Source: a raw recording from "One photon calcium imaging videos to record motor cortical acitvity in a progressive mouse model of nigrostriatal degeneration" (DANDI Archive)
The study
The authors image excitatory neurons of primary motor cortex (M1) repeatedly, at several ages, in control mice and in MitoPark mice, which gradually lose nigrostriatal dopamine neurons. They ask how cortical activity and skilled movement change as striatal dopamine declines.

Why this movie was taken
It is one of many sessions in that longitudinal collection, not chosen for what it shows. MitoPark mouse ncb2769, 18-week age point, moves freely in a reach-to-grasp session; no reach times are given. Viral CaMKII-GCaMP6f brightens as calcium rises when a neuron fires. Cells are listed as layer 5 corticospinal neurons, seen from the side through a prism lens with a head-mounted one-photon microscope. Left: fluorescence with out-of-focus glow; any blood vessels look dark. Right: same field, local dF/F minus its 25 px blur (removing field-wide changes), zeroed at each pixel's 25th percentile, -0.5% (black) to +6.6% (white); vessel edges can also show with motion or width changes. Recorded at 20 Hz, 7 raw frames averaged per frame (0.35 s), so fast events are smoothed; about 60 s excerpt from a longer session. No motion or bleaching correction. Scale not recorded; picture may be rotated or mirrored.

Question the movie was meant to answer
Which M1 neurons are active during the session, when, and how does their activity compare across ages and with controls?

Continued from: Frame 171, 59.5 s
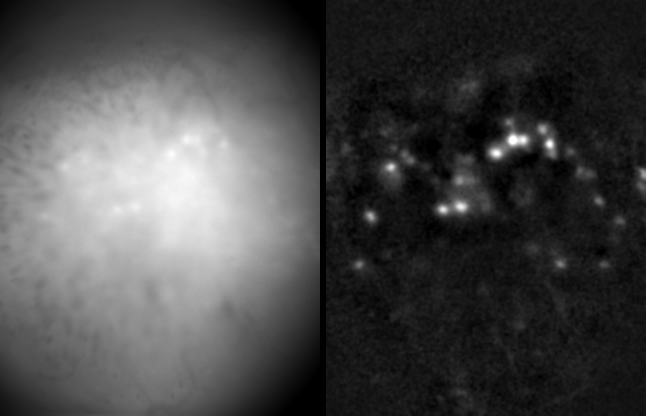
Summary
Layer 5 corticospinal neurons carry motor cortex output to the spinal cord. Their spikes admit calcium, so brightening GCaMP6f reports recent firing, and dimming lags the end of firing. Over about 60 s the population never fell fully silent, but its active members kept changing: the pattern of active sites still resembled itself after 1 s (correlation about 0.7), little after 3 s (0.4), and hardly at all after 7 s (0.1). Activity was broadest in the first seconds, nearly lapsed near 31.5 s and 54 s, and widened most near 18.9 s and from 58.4 s, with smaller bouts near 36, 45.5 and 57 s. A side group and ring-like cluster were active at 0 s; the ring had broken up by about 5 s, and isolated neurons below the main band came on from 6.3 s. Single sites usually stayed above half their peak for about 2 s, but some lasted far longer. Two touching inner side-group neurons shared one long episode, the upper from about 5 to 10 s and the lower from about 10 to 14 s; the lower fired again at 17-21 s. A far-lower cell had two strong bouts, peaking at 39.5 and 47.2 s. Shared excitation with cell-specific drive and local inhibition probably explains this pattern, but no inputs were measured.

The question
This movie answers it partly. It shows which sites were active and when: the side group and ring at 0 s, the lower inner neuron and a far-lower cell at 12.6 s, the cell below the side group at 23.8 s, scattered cells including the band's extreme end at 43.0 s, and the arc at 59.5 s. Vessels moved very little and kept their sharpness, so drift or focus does not explain the turnover. Blurred clusters cannot be counted reliably as single cells. The raw whole-field glow, removed in the processed view, tended to rise when more sites were active, so shared activity may be hidden. Without reach times, no activity can be tied to reaching. Turnover of this kind also appears in clips from two control mice of the same age, so it is not itself a sign of dopamine loss. Events were shorter in one control and fading faster in both, but these few clips may differ in expression, depth and behaviour, so they do not measure an effect of genotype or age.

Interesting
First, most sites here fade with a time constant near 2 s, far slower than a single-spike GCaMP6f transient. Tapering spike trains could do this, but so could slow calcium clearance or strong indicator expression, which can widen calcium signals in cultured cortical neurons (PMC9699699). I am confident that signals are slow, and that the longest plateaus need repeated spiking, but not that every slow fade reports a taper. Spike inference, simultaneous electrophysiology and expression-matched controls would test it.

Second, some neighbours seem to trade activity, as the touching inner pair does at 9-12 s, but this is not the rule. Before local background is subtracted, nearby sites rise and fall together, partly through scattered light; excess opposing pairs appear only after subtraction, near the distance over which it acts. Local inhibition is therefore a low-confidence reading. Demixing the raw data, then silencing interneurons, would test it.

Third, active neurons lie well outside the main band (12.6, 43.0 s). They could reflect an oblique view, a broad layer or other excitatory cell types, since CaMKII alone does not define projection. One far-lower cell shows a thin process toward the band at both of its calcium peaks, probably a dendrite. I am confident that somata are active there, not of their identity. Retrograde spinal labelling matched to histology would settle it.

